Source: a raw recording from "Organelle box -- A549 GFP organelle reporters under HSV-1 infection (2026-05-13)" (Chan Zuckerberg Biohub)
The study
Live A549 human lung adenocarcinoma cells, each well carrying one of eight GFP-tagged organelle markers, are filmed uninfected or with mCherry-tagged herpes simplex virus 1 (HSV-1) at MOI 3, on a spinning-disk confocal.

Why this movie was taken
It is one of 15 fields of the infected VPS35 well (B4); 9 fields of well A4 are the uninfected control. The collection allows each organelle marker to be compared with and without virus. Nobody chose this field for what it shows. Four panels show the same field: top left, GFP-VPS35 (retromer / endosomes), maximum projection that may not span the cells' whole depth; top right, label-free phase, one plane; bottom left, the virus's mCherry, which fills infected cells, one plane; bottom right, Hoechst (DNA), one plane. There are 8 frames, at 0, 3, 6, 9, 12, 15, 18 and 21 h after virus was added; cells can move, divide or detach unseen between frames. Scale 0.352 µm per pixel. Fluorescence is shown at fixed contrast with gamma 0.7, and the brightest parts can saturate. Bleaching, drift and focus are not corrected. Fields of one well may overlap and are not independent replicates.

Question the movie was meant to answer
Do the VPS35 signal, cell shape, nuclei and viral mCherry signal change over 21 h after virus is added, and if so when and in which cells?

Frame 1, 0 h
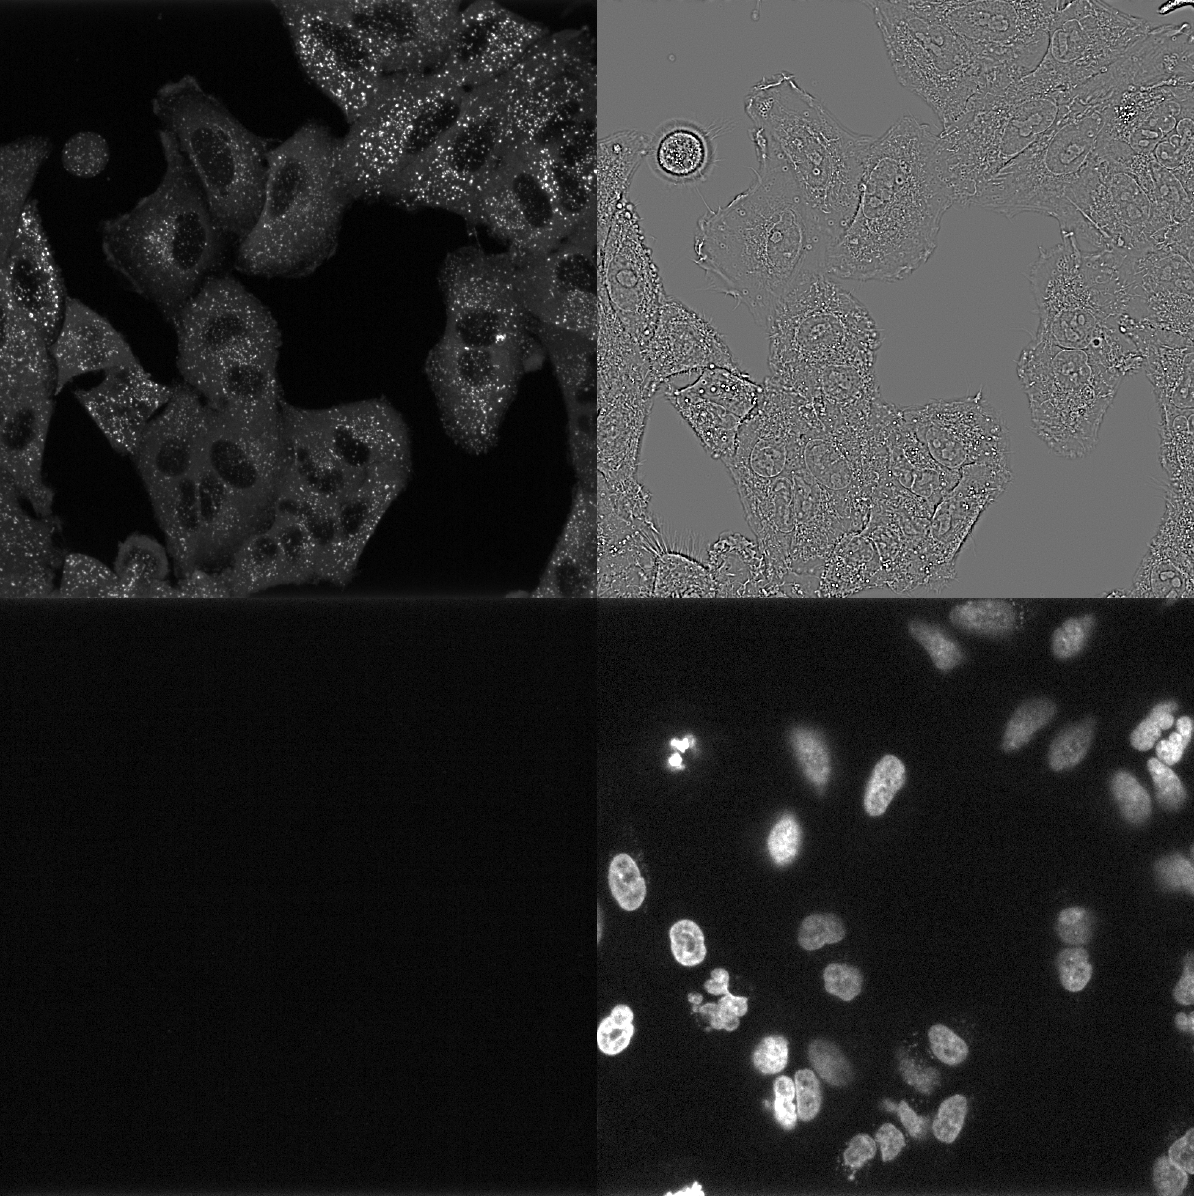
These A549 cells, an epithelial lung cancer line, are running normal endosomal sorting. VPS35 is the core of retromer, which cycles between the cytosol and endosome membranes, where it captures cargo such as receptors and returns it to the trans-Golgi network or plasma membrane. GFP-VPS35 accordingly marks scattered puncta, most likely endosomes, over a dimmer cytosolic pool, and is largely excluded from nuclei. Neighbouring cells already differ: one island has dense, bright puncta, while others have fainter puncta in a more diffuse cytoplasm, probably reflecting unequal expression and cell thickness.

HSV-1 fuses with the plasma membrane or enters by endocytosis, replicates its DNA in the nucleus, and acquires its final envelope on cytoplasmic membranes supplied partly by endosomal and Golgi traffic. The experiment asks whether retromer compartments change as this program unfolds.

At 0 h no cell shows viral mCherry above background, as expected before viral gene expression; this does not exclude bound or entering virions. Most cells are flat and spread in islands with open space between them, with intact nuclei and visible nucleoli. One cell beside the left island is a smooth sphere held by fine fibres, with its DNA packed into very bright, separated clumps; this fits a cell late in mitosis at least as well as an apoptotic one. Some other nuclei are lobed or fragmented. These features predate any viral effect and must not be credited to infection later.

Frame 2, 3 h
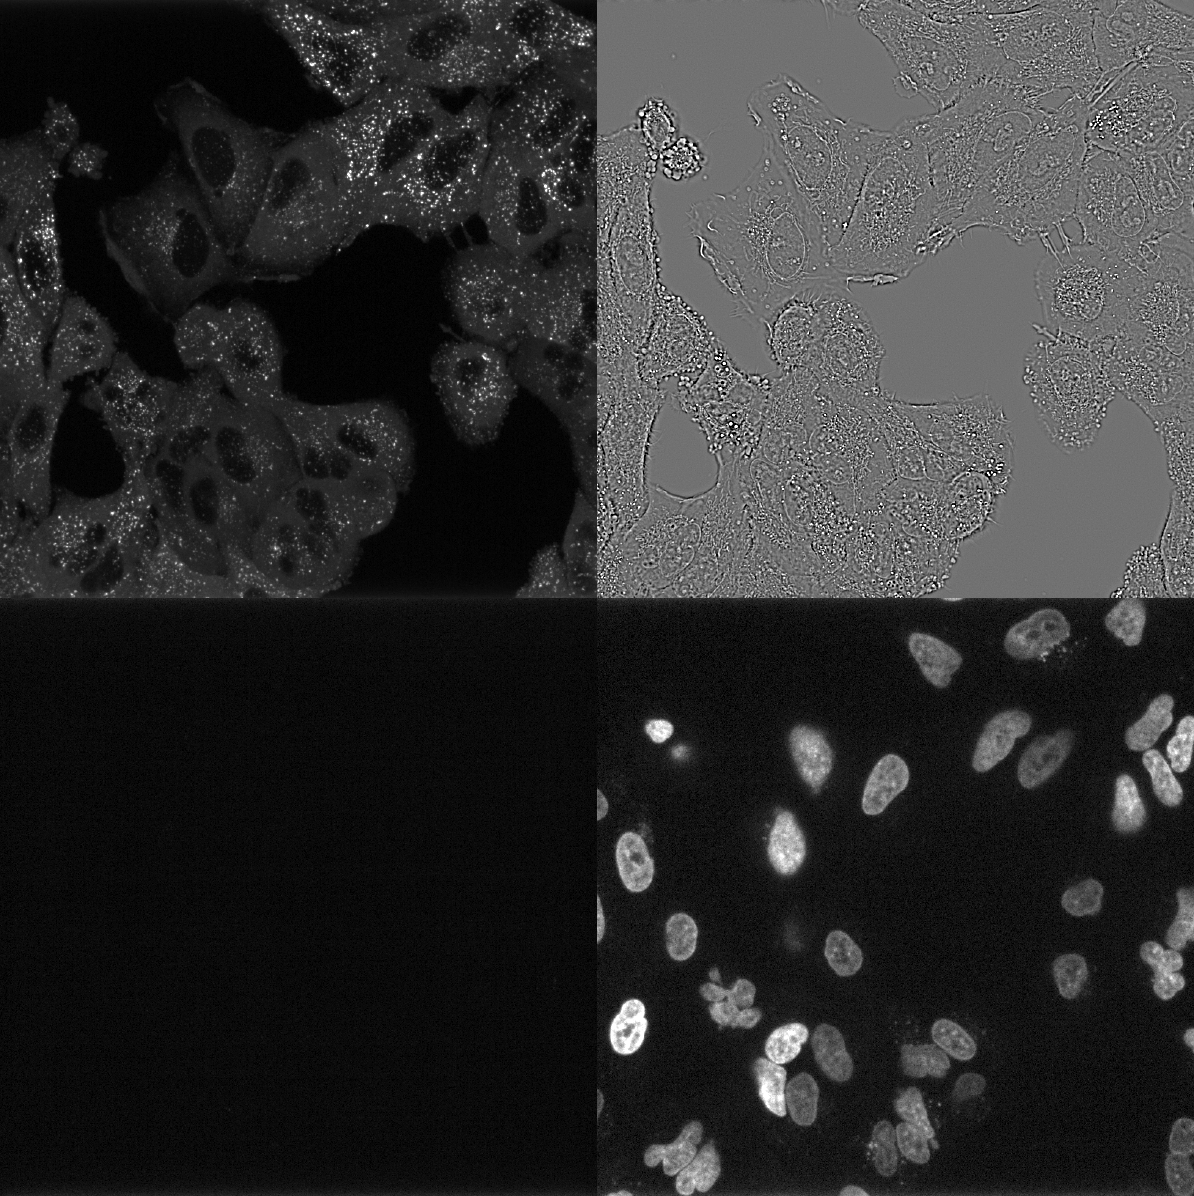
Retromer sorting continues in a population that is still moving and changing shape. VPS35 remains in discrete puncta outside the nuclei, with the same strong-to-weak differences between cells, so its endosomal recruitment shows no general loss. No cell has detectable viral mCherry. In other HSV-1 infections immediate-early genes are active by 3 h, so this probably reflects time needed for reporter expression and maturation rather than absence of infection.

The rounded cell beside the left island has probably finished dividing: in its place lie two blebbing cells, each with its own compact nucleus, one of them out of the Hoechst plane, and both still carry VPS35 puncta. That pairing favours mitosis over apoptosis for the clumped DNA seen at 0 h, although blebbing rather than prompt spreading suggests that the daughters are stressed or slow to re-attach.

The paired cells at the edge of the right-hand island have drawn in and moved apart, and thin strands now link the upper one to the island above, probably retraction fibres. In the central island one cell has rounded up, and its nucleus is probably now out of the Hoechst plane. Motility, mitotic rounding or early viral effects could each explain this; only a few cells do it. Most nuclei keep normal chromatin texture, their sharper detail being partly focus. The many-lobed nucleus persists in an attached cell, arguing against rapid apoptosis there.

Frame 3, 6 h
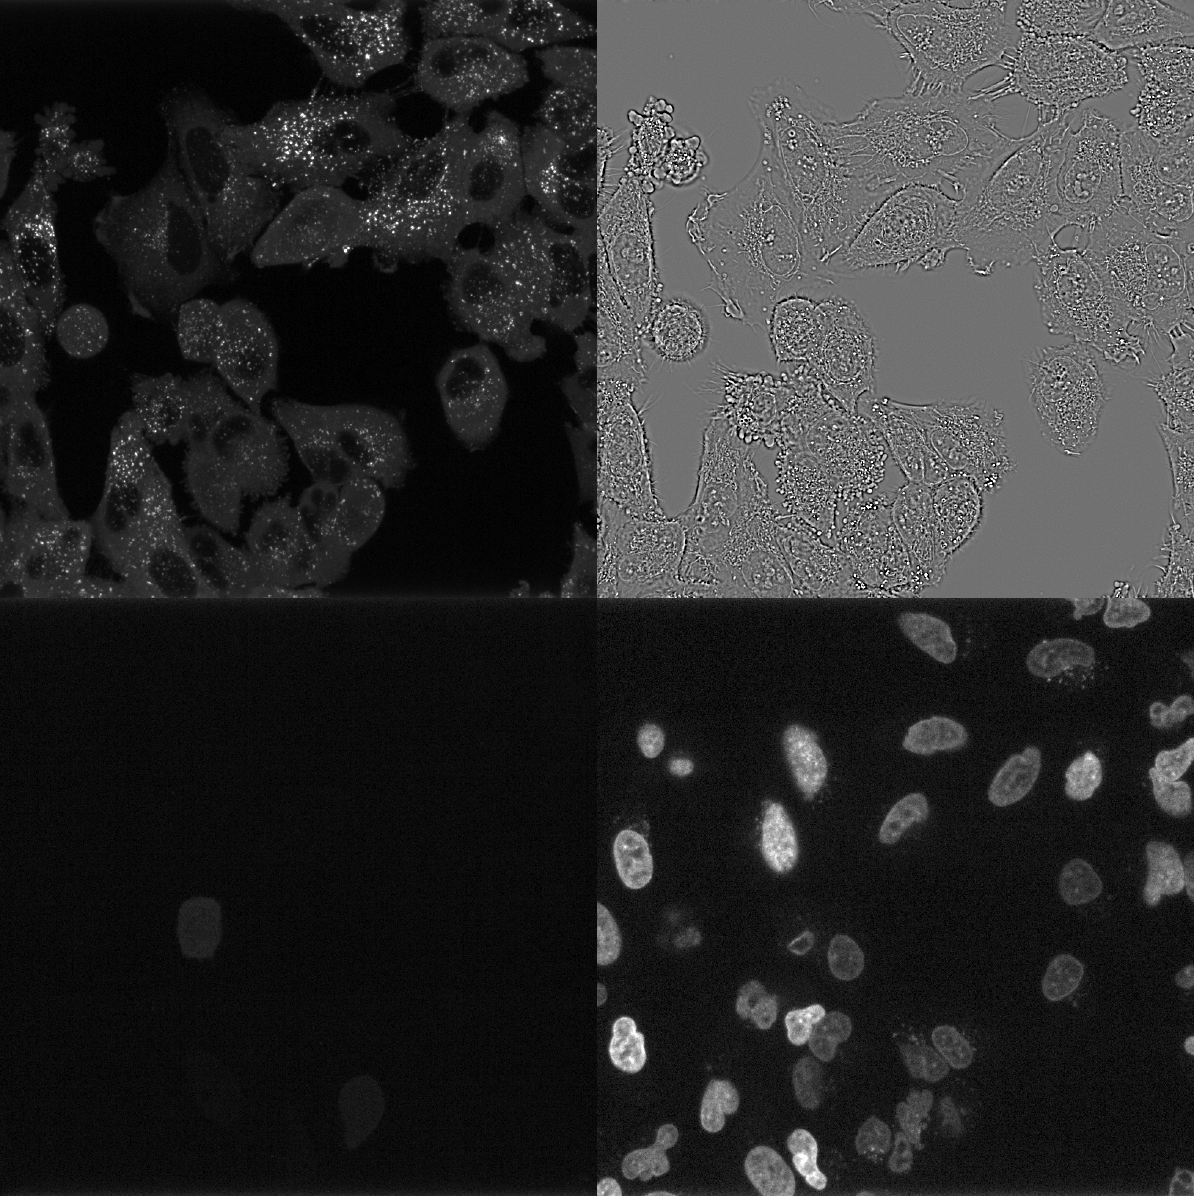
Viral gene expression has become detectable between 3 and 6 h, but only in a few cells. mCherry dimly fills the small cell in the central island that had already rounded by 3 h, and another compact cell at that island's edge. For the first, this favours an early infection effect over mitosis; its Hoechst now outlines a small, rim-stained nucleus, probably collapsed or cut off-centre by the plane. Rounded, thicker cells also give more signal in one plane, so flat neighbours may be expressing less visibly.

Cell shape is changing more widely than mCherry. A cell beside the left island has rounded completely without mCherry, and several others have narrowed, trailing retraction fibres. Early viral cytoskeletal effects, motility or stress could explain this.

VPS35 still marks puncta in most cells, so retromer recruitment persists. Its more even signal in rounded cells may simply reflect overlapping cytoplasm in projection. Some nuclei look smoother with a clearer rim, possibly early chromatin displacement, but focus could contribute.

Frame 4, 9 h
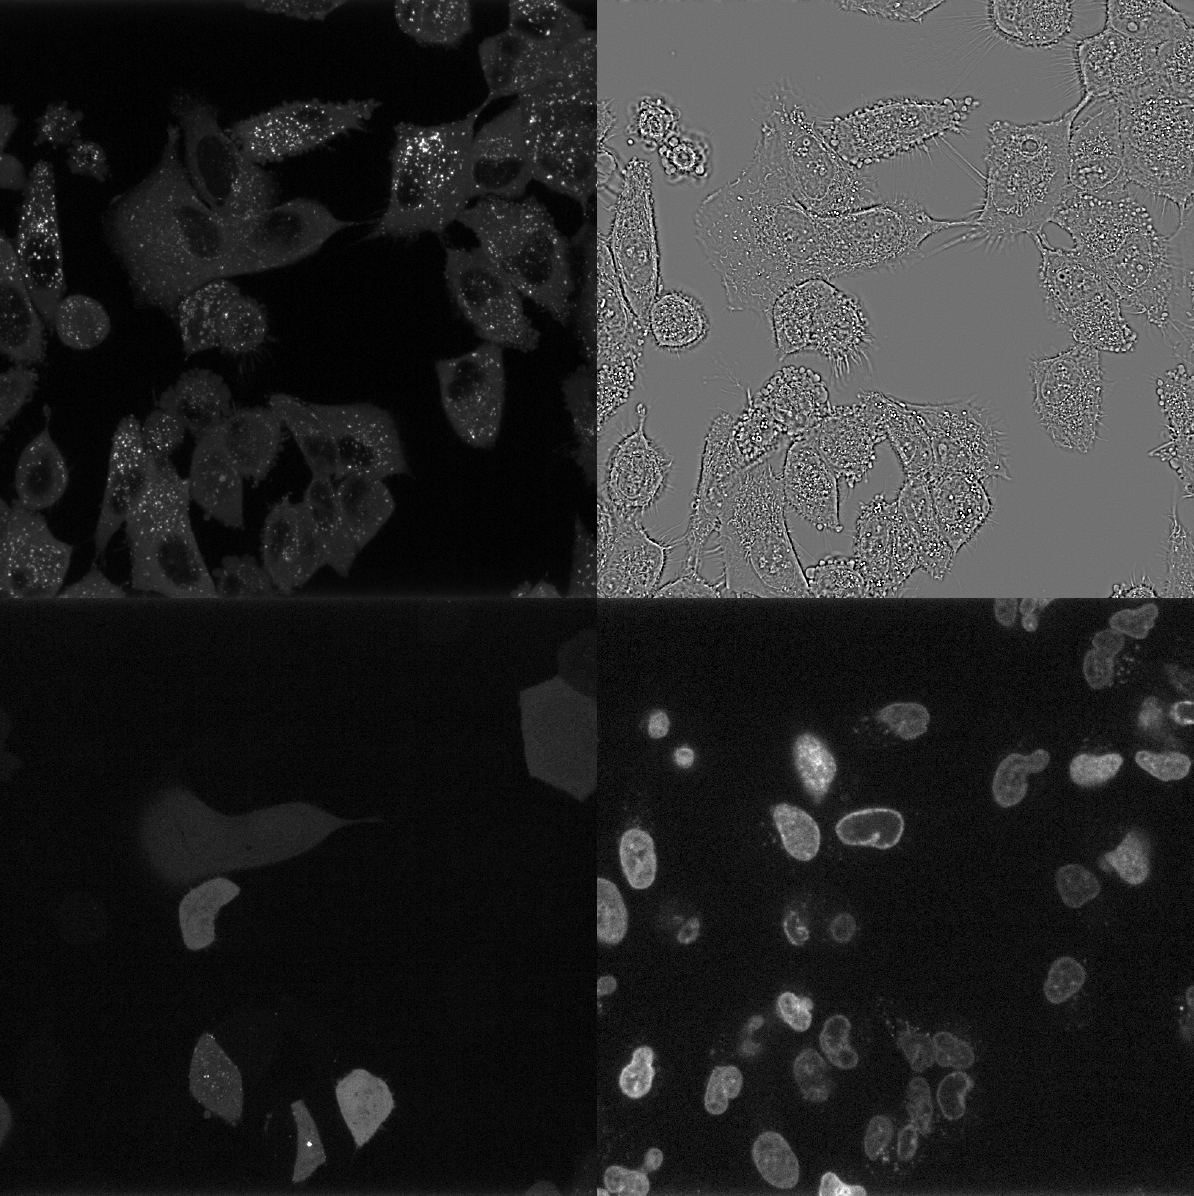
Viral gene expression is spreading unevenly, and one pair of infected cells has probably already fused. mCherry has brightened strongly in both cells that were positive at 6 h and has appeared in several more, including flat cells in the central and right-hand islands, so rounding is not required for expression. The rounded cell beside the left island is only barely positive.

In the central island, dim mCherry runs at one level from a newly positive cell across its neighbour. At 6 h the two differed nearly twofold in cytosolic VPS35; the dim one has now risen and the bright one fallen to a common level, although their nuclei remain apart. Mixing of host protein in both directions, with matching mCherry, is best explained by cytoplasmic fusion, which HSV-1 glycoproteins can drive. One of the pair now has Hoechst concentrated in a thin, infolded rim around a dark interior, as expected when replication compartments push host chromatin outward (PMC6832731); the other nucleus is still granular, so the nuclei are at different stages in shared cytoplasm.

The islands are loosening broadly, leaving spiky, tapered cells with retraction fibres, including mCherry-negative ones. Cells cover about a quarter less area than at 3 h, whereas cells in uninfected fields go on spreading, so this retraction is probably viral and runs ahead of the reporter. In infected fibroblasts, the viral shutoff protein lowers integrin-adhesion proteins by 8 h (PMC7925104), a plausible cause. VPS35 puncta persist widely, but the signal within cells is fading somewhat faster than in uninfected fields.

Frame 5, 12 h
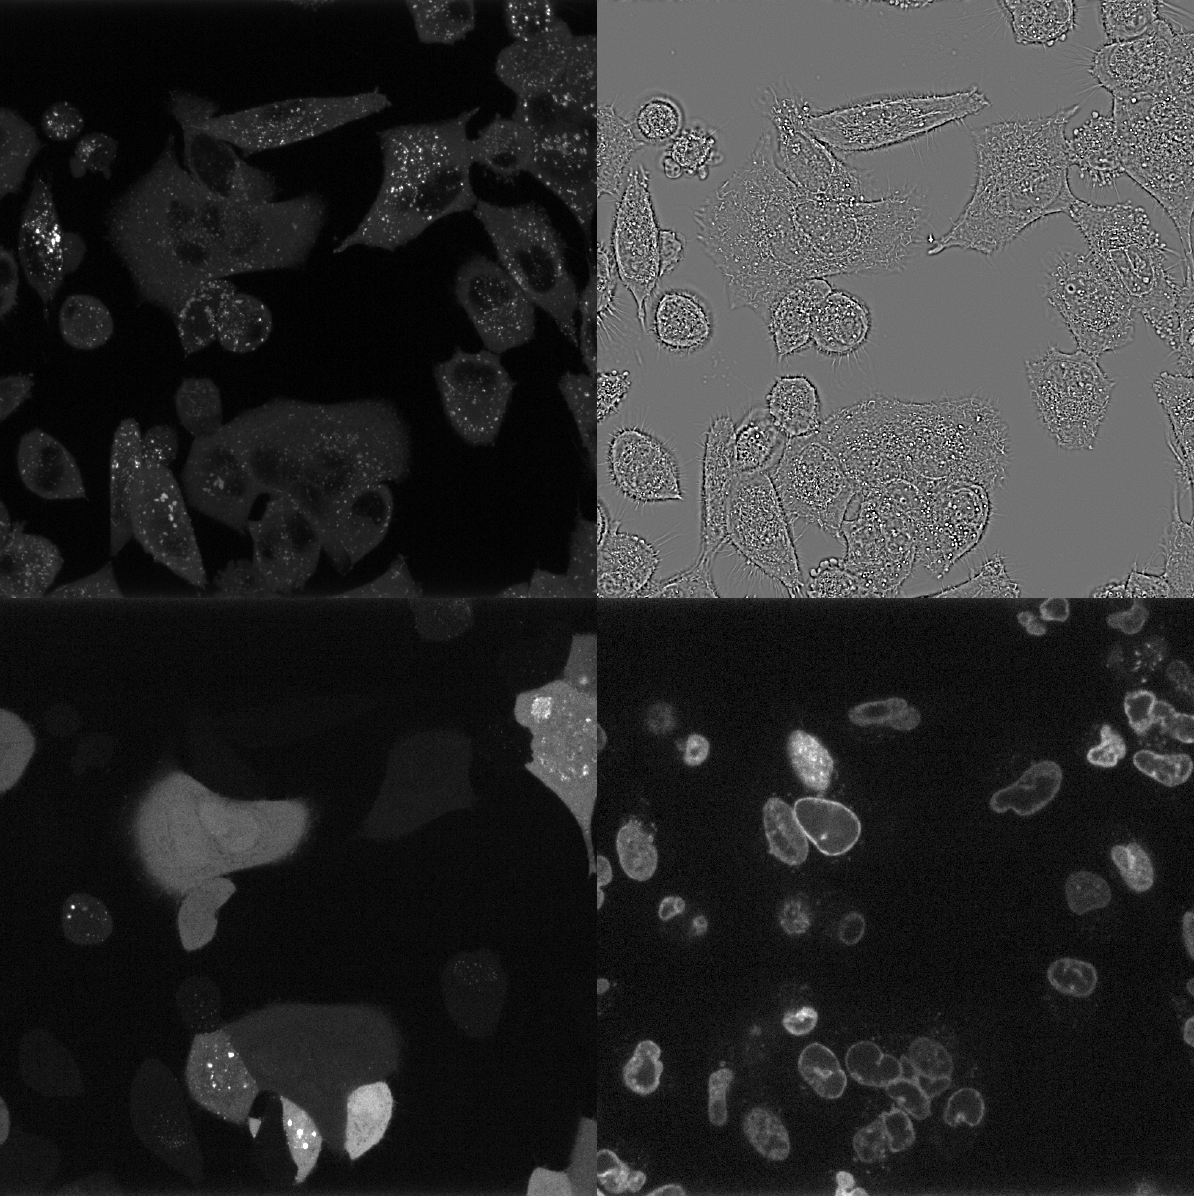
Fusion is probably extending to more infected cells. HSV-1 glycoproteins can drive this when they reach the cell surface. In the lower part of the field, separate cells seen at 9 h have become one broad sheet with even, dim mCherry and VPS35 cytoplasm around several crowded nuclei. In the central fused cell, mCherry has brightened evenly, and the two nuclei, apart at 9 h, now lie side by side, as expected within one syncytium. Two brighter lower cells and a punctate cell beside the sheet stay sharply bounded, so not all contacts merge.

Infection is advancing within nuclei too: the central rim nucleus has become larger and smoother, and its partner and many lower nuclei are now also rim-stained, as expected if replication compartments are displacing chromatin.

mCherry is detectable in more cells and forms puncta in several; these could be viral assemblies, aggregates or lysosomes. The cell beside the left island that had rounded by 6 h is now clearly positive, so in this cell rounding came before detectable reporter. The two cells left by the early division are faintly positive as well. The crescent-shaped positive cell, however, separates clearly from a rounded negative neighbour, so rounding alone does not identify an infected cell. VPS35 puncta persist, clustering near nuclei in the lower sheet.

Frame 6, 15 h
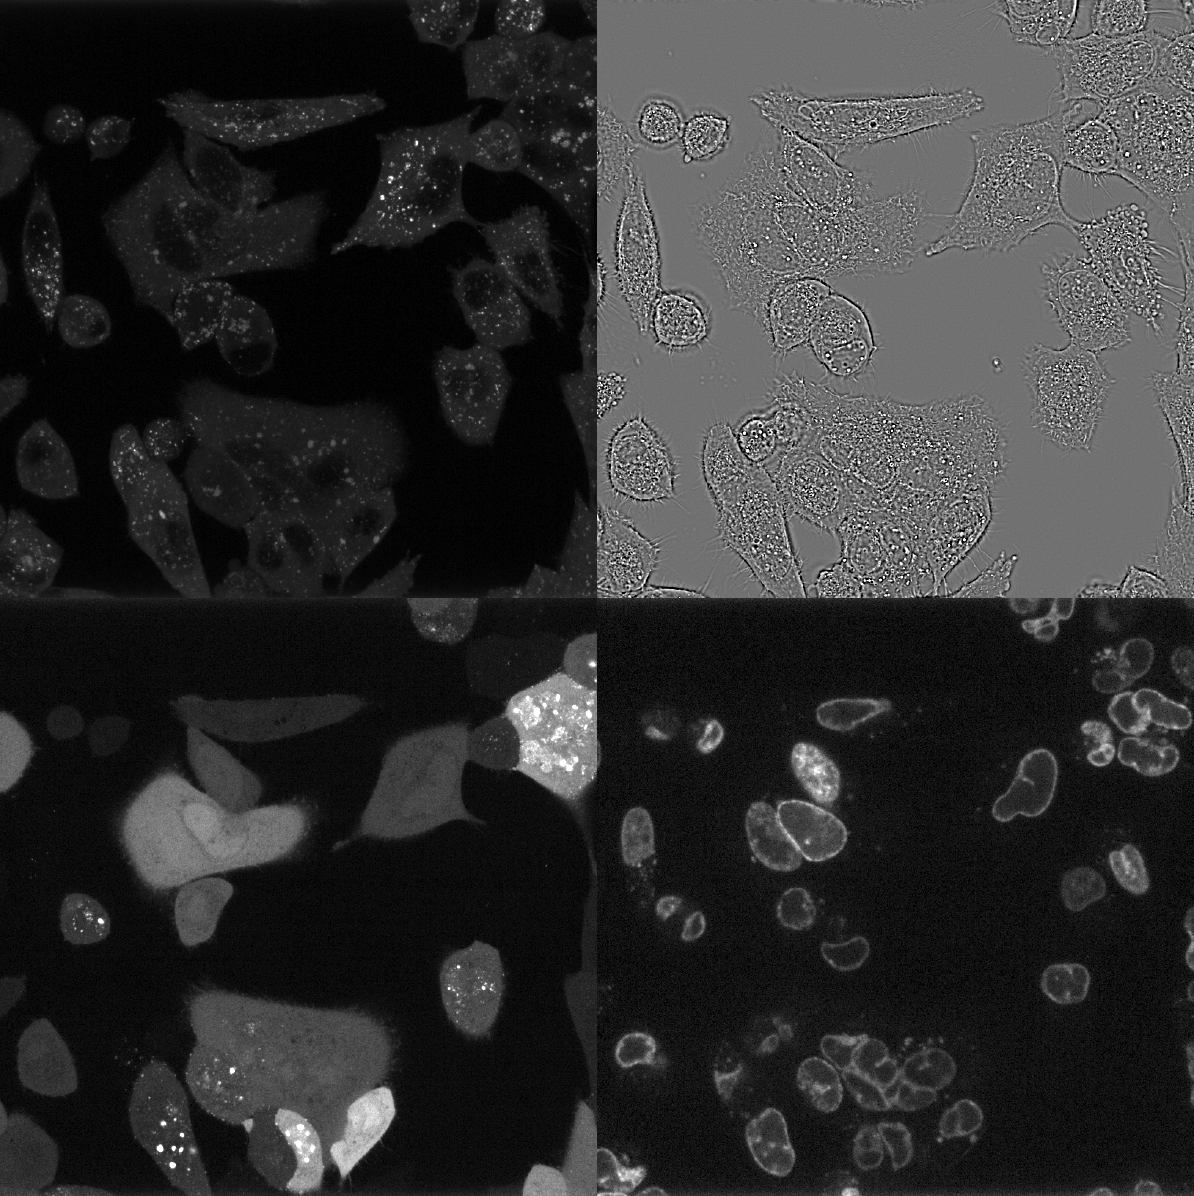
Viral expression is climbing in fused and unfused cells alike. The lower sheet has brightened nearly threefold while staying even around its many nuclei, which fits a shared cytoplasm supplied by several infected nuclei. It has now reached the level of the punctate cell on its left, but that cell keeps its own edge in phase and its mCherry has not fallen, so the match does not show that the two have fused. The two brightest lower cells also remain separate.

Viral expression is reaching late cells: the elongated and small tapered cells above the central pair are now clearly positive, and the flat cell to their right has brightened. The elongated and right-hand flat cells have smooth, rim-stained nuclei, consistent with replication compartments displacing chromatin, but the small cell's nucleus is still granular, so progression is not synchronous. The rounded central neighbour now has a rim-like nucleus without clear mCherry, so mCherry negativity may not exclude infection.

Large mCherry bodies have multiplied in some cells. VPS35 puncta persist but look coarser and somewhat fewer in the sheet, perhaps through endosome clustering or enlargement. The cells' VPS35 signal has fallen to about 60% of its starting level, below the roughly 77% kept by uninfected cells, so some loss beyond bleaching is likely, through reduced host protein synthesis or other infection effects.

